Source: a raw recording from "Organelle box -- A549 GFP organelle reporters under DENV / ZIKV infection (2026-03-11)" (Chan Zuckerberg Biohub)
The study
Live A549 human lung adenocarcinoma cells, each well carrying one of six GFP-tagged organelle markers, were imaged in 3D every 6 h on a spinning-disk confocal under dengue infection, Zika infection or no infection (two control wells), so that organelles and cell state can be compared across conditions.

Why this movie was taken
It is one of 9 Zika fields filmed with the EDC4 marker, all in well D5; nobody chose it for what it shows. Left: GFP-tagged EDC4, a marker for P-bodies, as the archive's maximum projection, which may not span the whole cell depth; gamma 0.7, reduced in size, brightest parts can saturate. Right: label-free phase of the same field, one plane, reconstructed from brightfield. 0.353 µm per pixel. Four frames, at 0, 6, 12 and 18 h after the first; filming began a few hours after virus was added, dose not given. No channel reports which cells are infected. Cells can move, divide or detach unseen between frames. Contrast is fixed across the listed movies; bleaching, drift and focus are uncorrected. Fields of one well may overlap and are not independent replicates.

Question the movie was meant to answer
Do the distribution and brightness of GFP-EDC4, and the shape and number of the cells, change over 18 h in a Zika-infected well, and if so how?

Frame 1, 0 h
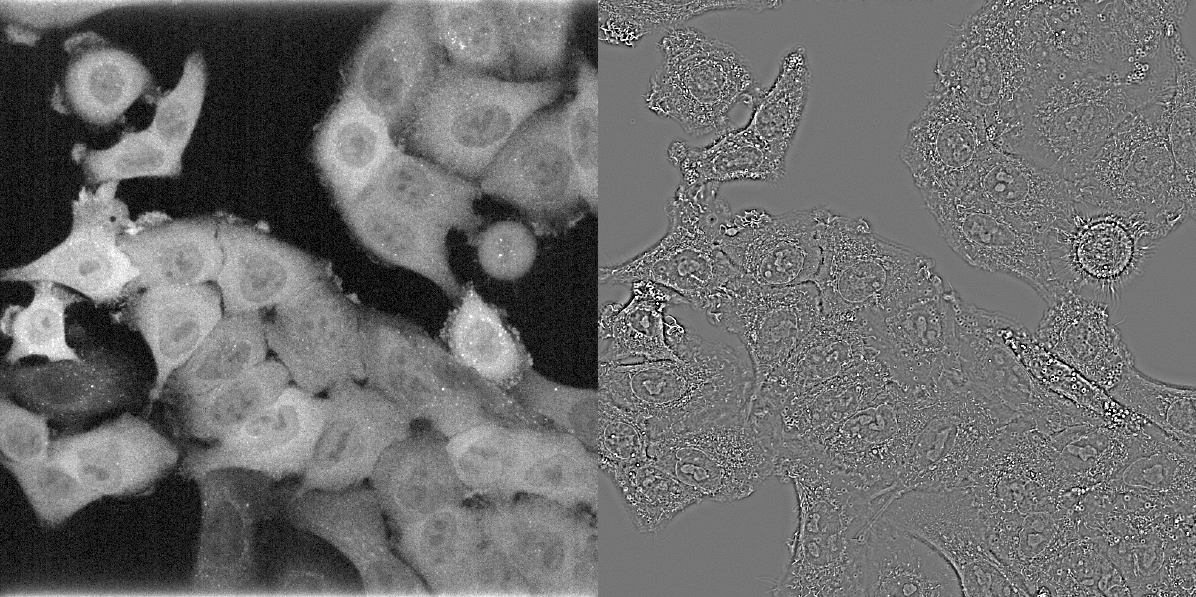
These A549 cells carry GFP-EDC4, the scaffold that brings the decapping enzyme DCP2 together with its activators, so that mRNA can lose its cap and be degraded by XRN1. EDC4 exchanges between a dispersed cytosolic pool and P-bodies, condensates of untranslated mRNA and decay factors. Zika's capped RNA genome is translated and copied in the cytoplasm, and in other work flaviviruses stall XRN1 and often reduce or remodel P-bodies. The experiment asks whether that balance, and cell survival, shift over 18 h.

A few hours after virus addition, most GFP-EDC4 is dispersed: cytoplasm glows evenly, with only a few small puncta, probably P-bodies, per cell. They stand out best in the large dim cell at the left edge, where little diffuse signal hides them. Nuclei are only slightly dimmer, perhaps because the projection includes overlying cytoplasm, while nucleoli exclude the marker. Expression varies widely between neighbours, and compact cells look brighter partly because they are thicker.

The cells form mostly intact, spread epithelial islands with open gaps. One rounded cell, fringed by what look like retraction fibres, may be in mitosis or detaching. Nothing here identifies infected cells; this is an early reference, not an uninfected baseline.

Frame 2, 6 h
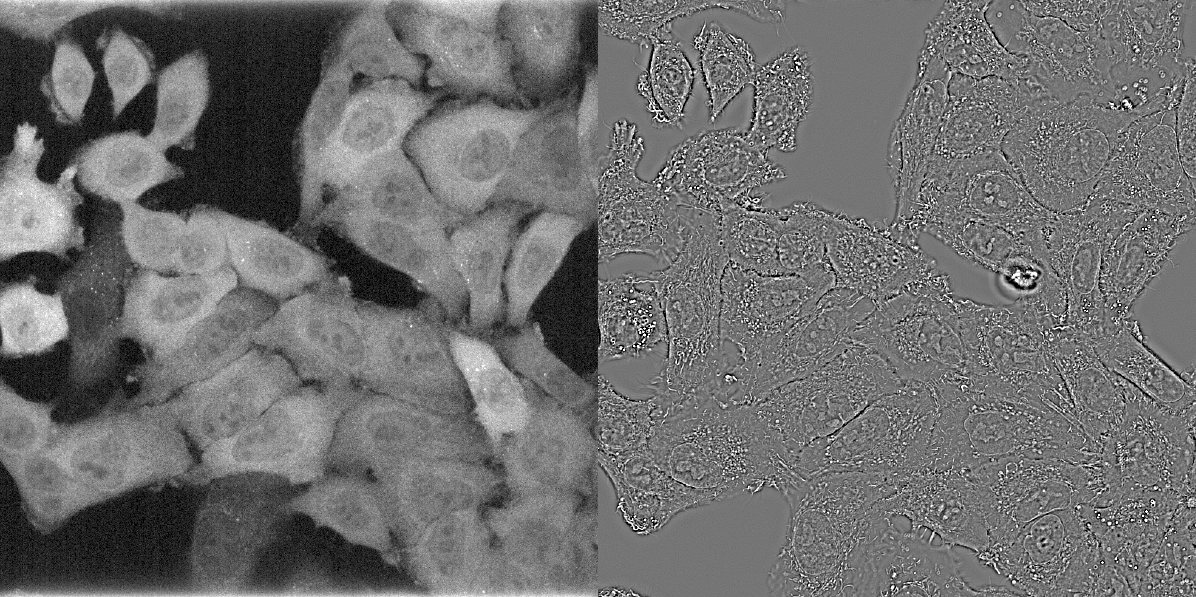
The cells are still moving and probably dividing, with no clear reorganisation of EDC4. Where the rounded, fibre-fringed cell sat at 0 h, two slim, spread cells now lie side by side. They are probably its daughters, which favours the mitosis reading over detachment, although a neighbour could have moved in. Likewise, the lone cell beyond the island at upper left has given way to two smaller cells, probably another division. The islands have also shifted and spread, narrowing the gap between them, so most cells keep adhesion and motility.

GFP-EDC4 remains mainly dispersed. The dim cell at the left has become narrow and wedged between neighbours, yet it retains discrete puncta, so its P-bodies have not been lost. A few puncta elsewhere do not establish a trend. Brighter cells may just be thicker or more compact. The refractile body in the gap lacks GFP and could be debris. Any infection here has not yet caused obvious widespread cell loss.

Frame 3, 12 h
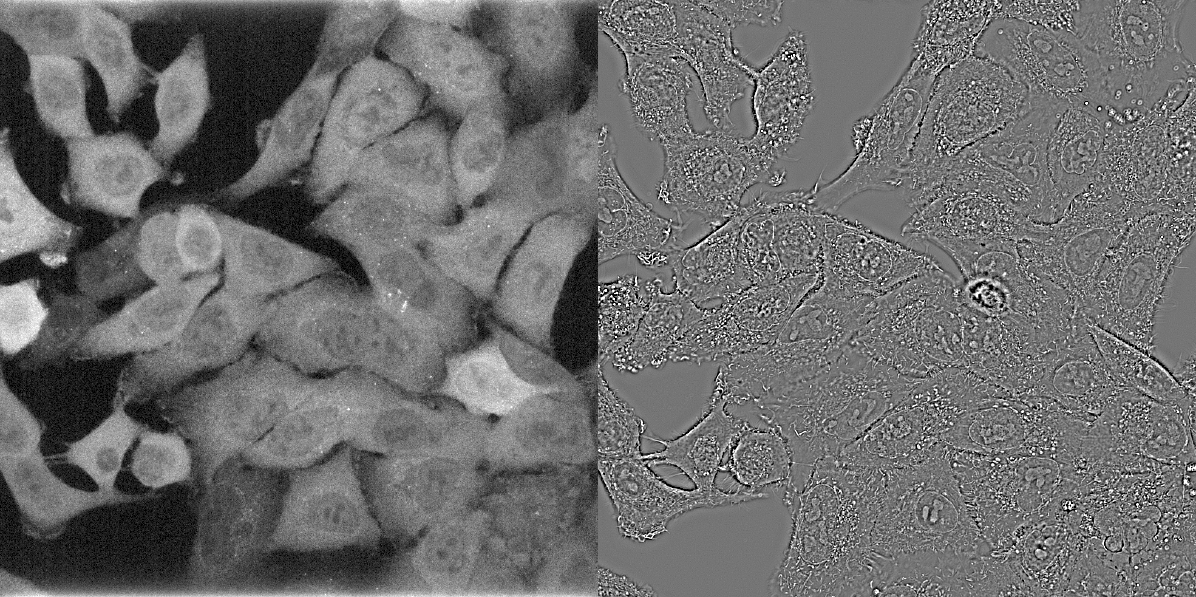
Most cells keep spreading and probably dividing, so any infection has not visibly stopped proliferation or motility, but the first cells now look unhealthy. At the lower right a cell has a mottled GFP-EDC4 signal and, in phase, a lobed outline with rounded inclusions. This may be early vacuolation or nuclear deformation.

The dim, punctate cell on the left has given way to two similarly dim cells, probably its daughters. Together they show fewer clear puncta than the single cell at 6 h. Division could redistribute or dissolve P-bodies as well as Zika could, although the rounded, probably mitotic cell at 0 h still held two bright foci, so any loss in mitosis need not be complete. Two compact cells joined to a neighbour by thin processes at the lower left are probably another new pair. An elongated cell now bridges the two islands.

GFP-EDC4 elsewhere stays mostly dispersed, but its diffuse signal has dropped by about a tenth since 0 h. Uninfected fields dim by a similar 7 to 14%, so bleaching or cell spreading could explain it. The brightest new foci, near the centre, coincide with the refractile body and may be debris rather than enlarged P-bodies. The small bright oval cell overlaps its neighbour, so added thickness could explain its signal; whether it is being squeezed out is unclear.

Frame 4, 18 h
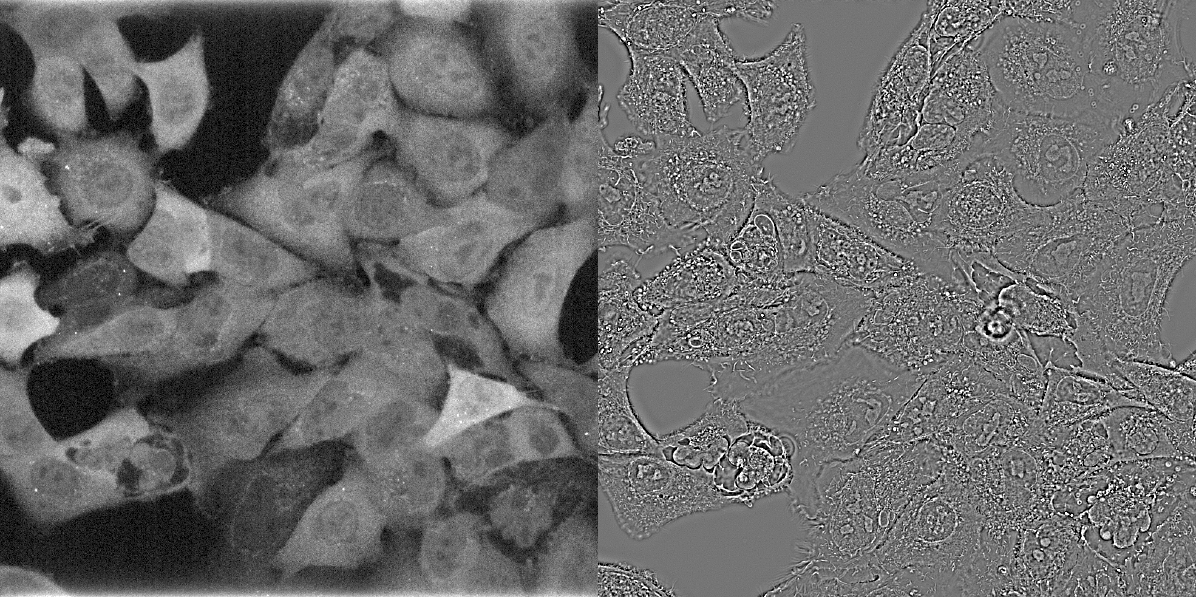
Cell damage is now clear and affects several separate places, although most cells remain spread and adherent. At the lower left, where the two compact cells sat, a body is packed with large vacuoles that exclude GFP-EDC4 and separate rounded, GFP-positive lumps. The lower-right cell has become strongly lobed: its thin periphery has lost more than half its GFP while the centre keeps most of it, so cytoplasm has probably drawn inward. Beside the former oval cell, a neighbour contains ring-edged inclusions in phase. The elongated cell that bridged the islands has pulled back and turned granular, with a GFP-poor end and a cluster of small foci. Around the central refractile body, ragged gaps separate thin processes, so cells there have probably retracted too.

Two other fields of this Zika well also show vacuolated or granular cells at 18 h, whereas three fields from the uninfected wells show mostly smooth, spreading sheets. That favours viral cytopathic effect, and Zika is known to cause paraptosis-like vacuolation in other cells [PMC7508361]. Apoptosis or engulfment could look similar, and infection remains unmarked.

EDC4 stays mainly dispersed, and the dim cells at left keep a few discrete puncta, so P-bodies persist. Diffuse signal is about 18% below 0 h, close to the fall without virus. The small oval cell is no longer distinct; its fate is unclear.

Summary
EDC4 scaffolds the mRNA-decapping machinery and exchanges between the cytosol and P-bodies, where untranslated mRNA collects. In these A549 cells, most GFP-EDC4 was dispersed throughout, with sparse puncta that are probably P-bodies. Other work shows that flaviviruses stall XRN1 and disrupt P-bodies [PMC3939463], but no such change was clear here.

The cells stayed motile and probably kept dividing. A rounded cell at 0 h had given way to two slim cells by 6 h, a lone upper-left cell was likewise replaced by two, and the dim punctate cell at left gave way to two dim cells by 12 h. Islands spread and partly closed their gap.

Damage came late and appeared in several places. A lower-right cell was mottled and lobed at 12 h and strongly lobed, with a GFP-poor periphery, at 18 h. By then a large vacuolated body stood where two compact cells had been, a cell at upper left held ring-edged inclusions, the elongated bridging cell had turned granular and pulled back, and ragged gaps opened near the central refractile body. Two other Zika fields showed similar damage and three uninfected fields did not, so viral cytopathic effect is the likeliest reading. Ordinary death and engulfment remain possible in any one cell.

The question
Partly. GFP-EDC4 showed no clear redistribution in healthy-looking cells. Its diffuse signal fell by about 18% over 18 h, but uninfected fields fell by 13 to 18%, so bleaching and cell spreading could account for this; two other Zika fields fell by 25 and 31%, which hints at an extra loss without proving it. Puncta stayed sparse, and automatic counts were too close to noise to give a field-wide trend. They fell in the dim cells between 6 and 12 h, perhaps with division. Projection, thickness and focus also limit that judgement. Cell shape clearly changed, first through spreading and probable division (6 and 12 h), then through vacuolation, granularity and retraction (18 h, beginning by 12 h at lower right). The area of strongly textured phase signal rose from about 3 to 8% of this field and rose in both other Zika fields, but fell in all three uninfected fields. Cell number probably rose locally, without widespread loss, but cells crossing the field edge prevent a firm count. The contrast with uninfected wells supports a Zika effect on cell shape. It is not proof, because fields of one well are not independent and no channel marks infected cells.

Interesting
1. Nuclei carry substantial GFP, with darker nucleoli inside them. Overlying cytoplasm alone would not readily outline nucleoli, so a nucleoplasmic pool is likely, refining my 0 h reading. It could be imported EDC4 or a cleaved GFP fragment. Confidence: moderate. Test: single z-slices, nuclear fractionation and anti-GFP blots.

2. Discrete puncta are easy to see in the dim left-hand cells, while many much brighter cells show few, although one bright cell at 0 h has many. Condensation may depend on mRNA or partner proteins more than on EDC4 level, or diffuse signal may mask puncta. Confidence: low. Test: stain DCP1A and DDX6, and score puncta against expression in 3D.

3. The vacuolated body at 18 h occupies the site of a compact pair, probably newly divided, seen at 12 h. Recently divided cells may be vulnerable, or one cell may be engulfing another. Confidence: low. Test: faster imaging with membrane, ER and caspase reporters, plus Zika NS3 or dsRNA staining, alongside uninfected wells.

